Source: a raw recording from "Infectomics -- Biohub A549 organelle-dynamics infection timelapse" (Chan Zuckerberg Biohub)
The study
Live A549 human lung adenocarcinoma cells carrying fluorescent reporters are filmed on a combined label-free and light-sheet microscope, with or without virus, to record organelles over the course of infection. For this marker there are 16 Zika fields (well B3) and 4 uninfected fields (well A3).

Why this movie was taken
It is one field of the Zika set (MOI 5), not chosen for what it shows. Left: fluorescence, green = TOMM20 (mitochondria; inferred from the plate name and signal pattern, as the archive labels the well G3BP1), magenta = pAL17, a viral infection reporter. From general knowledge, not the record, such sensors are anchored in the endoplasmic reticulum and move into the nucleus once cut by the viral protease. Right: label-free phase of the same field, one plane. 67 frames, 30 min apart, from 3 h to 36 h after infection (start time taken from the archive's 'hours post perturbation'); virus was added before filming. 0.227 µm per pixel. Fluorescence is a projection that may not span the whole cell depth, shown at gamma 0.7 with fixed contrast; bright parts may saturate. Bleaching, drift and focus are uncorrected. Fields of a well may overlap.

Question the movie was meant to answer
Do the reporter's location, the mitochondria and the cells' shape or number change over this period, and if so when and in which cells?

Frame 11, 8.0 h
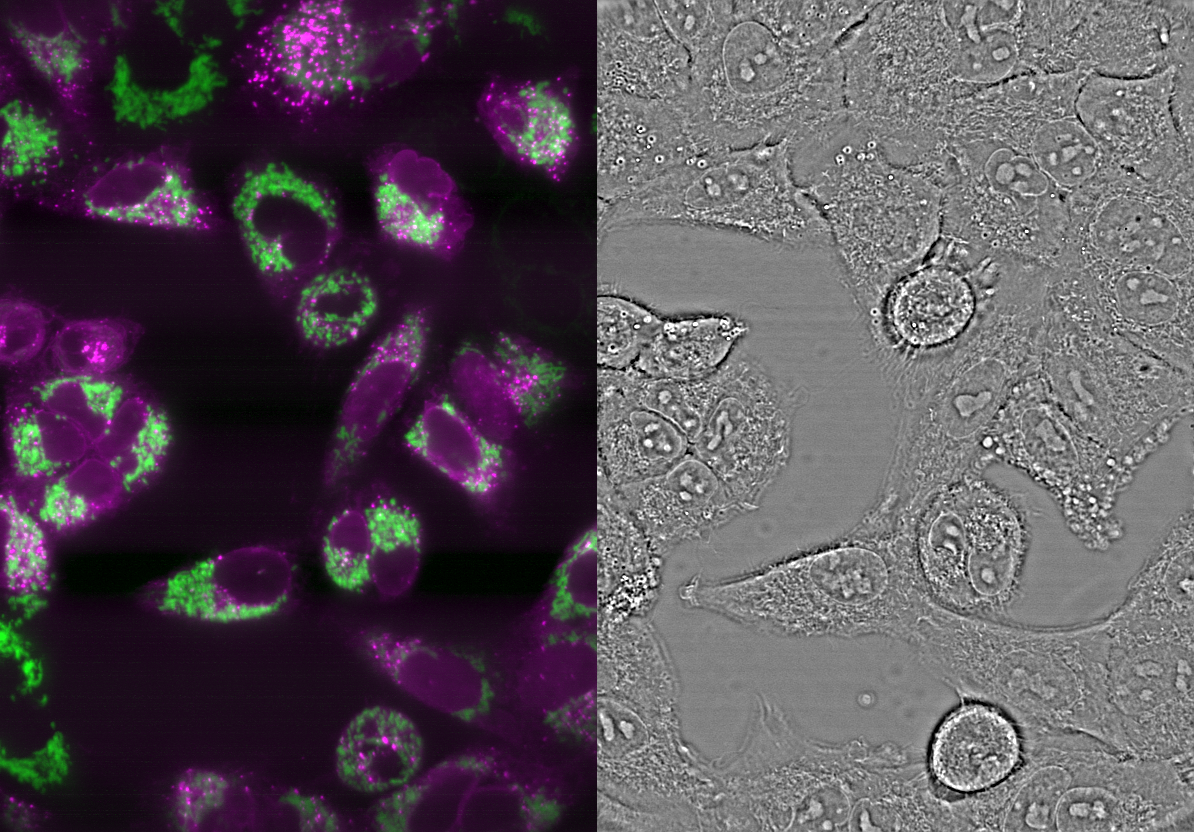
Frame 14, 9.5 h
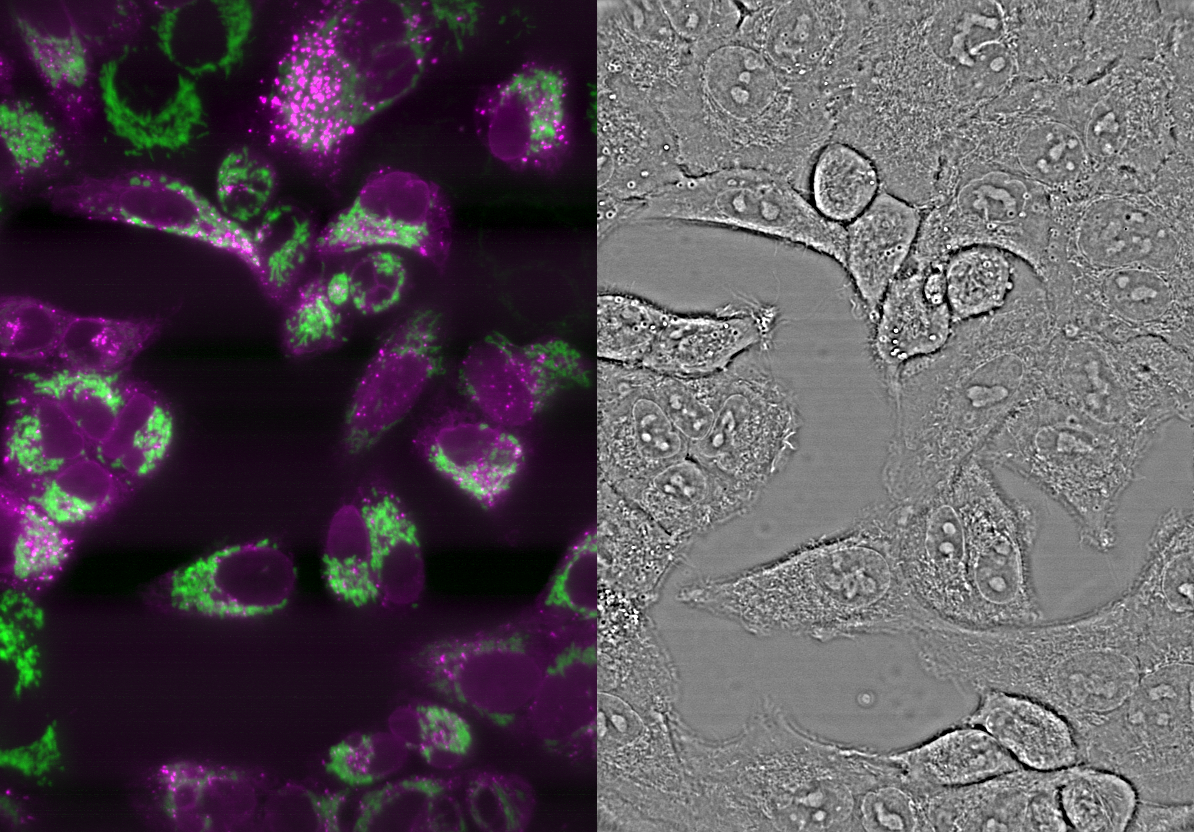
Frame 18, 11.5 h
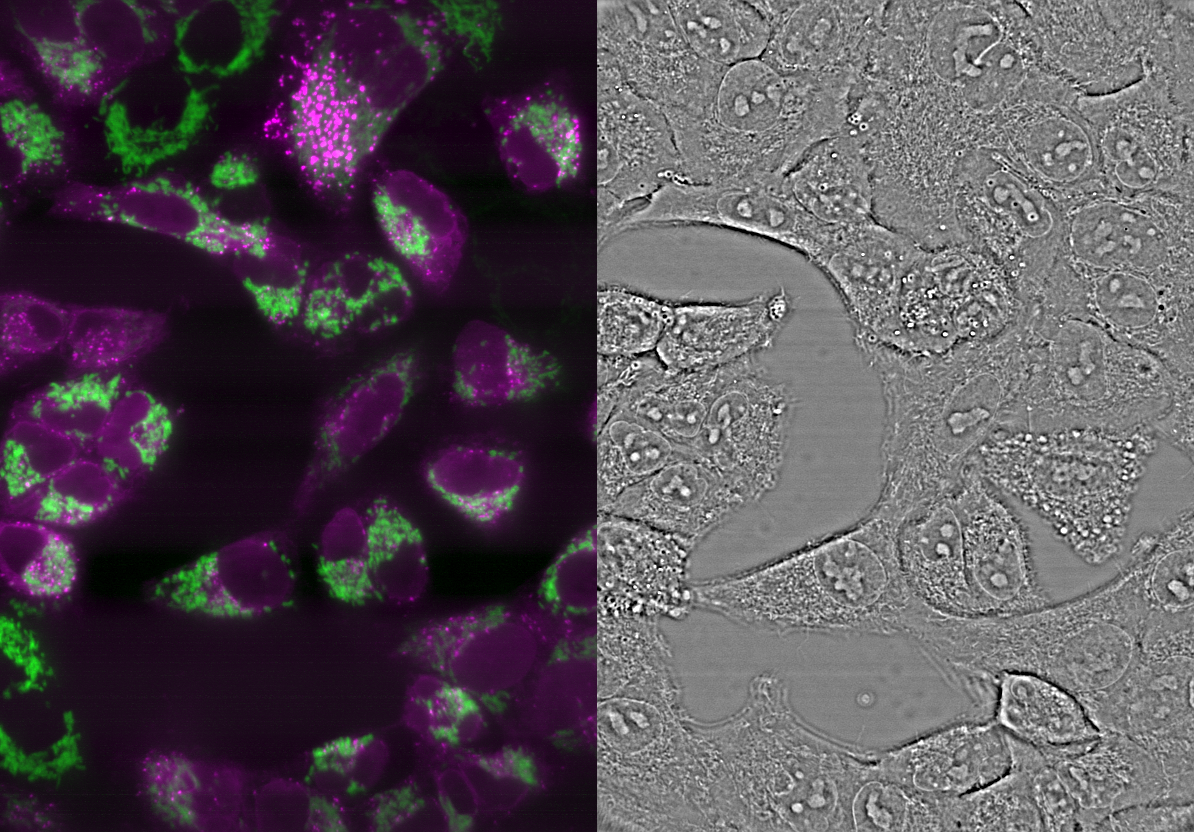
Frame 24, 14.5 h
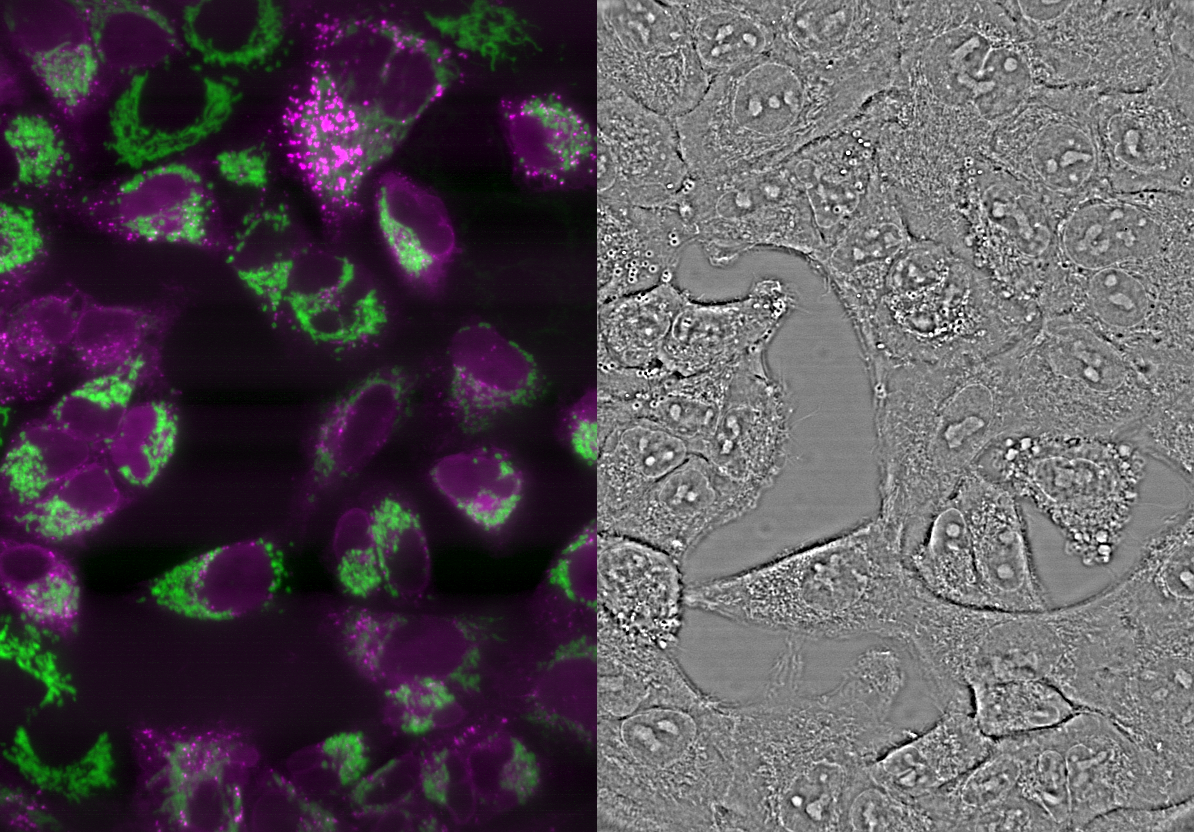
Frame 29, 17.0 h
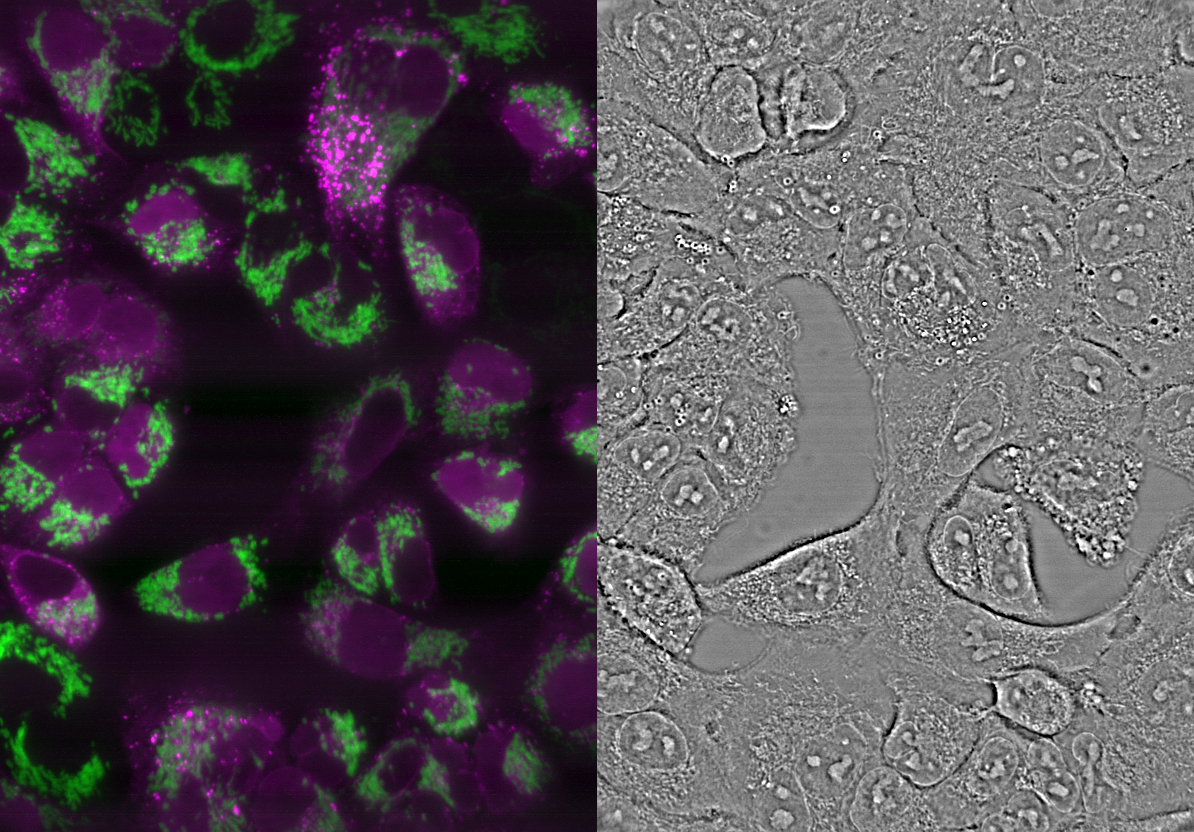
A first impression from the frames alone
Spindle cell fragments abruptly while its pAL17 never enters the nucleus and the nucleus grows darker over time. The spindle nucleus holds a haze about equal to its cytoplasm early, then becomes a clear void with a visible envelope by about 18-20 h, the opposite of its neighbours. The cell stays flat with a fine mitochondrial network until 33.5 h and is fragments at 34.0 h. It bears enough reporter to be scored, so low expression does not explain the dark nucleus. Inference: it could be uninfected and killed by neighbour-derived signals, infected with little cleavage, or dying for an unrelated reason. The early haze could be out-of-focus reporter that disappeared as the cell thinned.

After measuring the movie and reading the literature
Cell dies without ever showing infection signal
In a Zika-exposed culture, one cell whose infection sensor never moved to its nucleus was flat at 33.5 hours and blebbing at 34 hours, after three sensor-positive cells near it had died; by then its nucleus was about as dark as those of uninfected cells, and why it died is untested.

Said first: nothing in these files marks virus or caspase, and the death rate of dark-nucleus cells was not measured, so the cause of this death is untested. What follows concerns one cell.

Seen. The protease sensor sits on the endoplasmic reticulum until a viral protease frees it to enter the nucleus (general knowledge). Most cells in this Zika field light up their nuclei; the spindle cell beside the gap does not. Its nuclear signal falls from 151 units at 8 h to 54 at 19 h and stays at 41-61 to 33.5 h, against 125-330 in three bright neighbouring sites. It is flat with a fine mitochondrial network at 33.5 h, rounded and blebbing at 34 h, then a cluster of blebs. The overlapping field B_3_001000 shows the same cell with the same end: confirmation, not a second case. About 5 other dark-nucleus cells with reporter survive in the field, so about 1 of 6 died (by eye).

The darkening. In two of two uninfected fields, sampled nuclei also end as voids: nucleus-to-cytoplasm ratio 0.36 and 0.46 at 33.5 h, against 0.36 here. So a dark nucleus needs no virus. The timing counts against a full match: the controls were still at 0.58 and 0.57 at 19.5 h, when this cell was at 0.41, and it rebounded to 0.53 at 22 h. Fading and spreading are plausible and untested.

The death. Three nuclear-positive cells, 32-46 µm away, died first: two fragmented and one shrank. The spindle cell follows the blebbing course of two of them. Its nucleus is indented late beside a juxtanuclear mass, which is not specific. Infection that killed before visible cleavage is my first choice at about 45%, an unrelated death about 35%, a bystander death about 20%. Surviving dark-nucleus cells speak against a bystander wave, surviving positive cells against a simple link of infection to death, and one Zika field shows little late damage.

Projection. A projection of limited depth could create the early haze and its loss, and could hide faint nuclear signal; a visible nuclear rim makes missing a bright nucleus unlikely. It could not create the death, which both channels show. The 30-min step limits 'abrupt'.

In print. McFadden and colleagues filmed A549 cells with a Zika protease sensor: about 80% of translocated cells died against fewer than 10% of untranslocated ones, with rare apoptosis without translocation named in Methods. Interferon-driven bystander death is known for La Crosse virus in keratinocytes. The archive has no paper. Little is new beyond one cell's description.

End-point stains and tracked deaths in all 16 Zika and 4 control fields would decide it.

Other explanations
1. Unrelated or imaging-related death (about 35%). For: one cell; background sickness exists in controls (a shrunken, blebbing cell persists in A_3_001000). Against: that cell was abnormal long before, and no quick flat-to-fragments change was seen in two controls, at sparse sampling. Phase texture reaches 145 and 131 (thousand px) in two Zika fields by 36 h against about 62 in two controls, but only 34 in B_3_001002, so it does not separate the groups cleanly.
2. Uninfected bystander killed by neighbours' signals (about 20%). For: reporter behaves as if uncut; three earlier deaths within about 32-46 µm. Against: about 5 other dark-nucleus cells survive; fewer than 10% of untranslocated A549 cells died in a like assay. Clustering of deaths was not tested against chance.
3. Artefact. Splice, focus jump or lost track: very unlikely (no repeated frames, both channels agree, overlapping field agrees). Projection: see full report.

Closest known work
Nearest: PMC5850402 (McFadden 2018; passages opened). Same: A549 cells with an ER-tethered Zika protease sensor filmed live; by 40 h after translocation about 80% of nuclear-positive cells died against fewer than 10% without translocation, and Methods handle 'rare cases that apoptosis was observed without preceding nuclear GFP translocation', treating those cells as uninfected. Different: mitochondrial label, label-free phase, and an uninfected comparison of nuclear darkness. Left as new: only the description of one such cell's darkening nucleus. PMC7150866 (passages opened): interferon-beta-dependent death of non-infected bystanders with La Crosse virus in keratinocytes; other virus and cell. PMC7349056 (passages opened): RIG-I limits Zika apoptosis in A549; population level. PMC9640912 (passages opened): dengue ER sensor, nuclear signal from about 8 h, corrects for non-specific signal over the nucleus; no death of negative cells in the passages read. PMC5572413 (abstract only): Zika, non-cell-autonomous neuronal death.

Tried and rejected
Cytoplasm box at frames 5 and 9 fell off the narrow cell, values dropped. First measuring script failed on array size. Whole-field phase texture is a rough proxy, raised by mitosis and crowding, and not used as a death count. In A_3_000000 the round bright bodies in sampled frames look like mitoses and were not counted as deaths. The vacuolated triangular cell in B_3_002000 keeps a dark nucleus but is intact at the end. The large cell breaking up there at about frames 56-58 had nuclear reporter. My first claim that the darkening simply matches uninfected cells was narrowed: it matches at the end, not in timing.

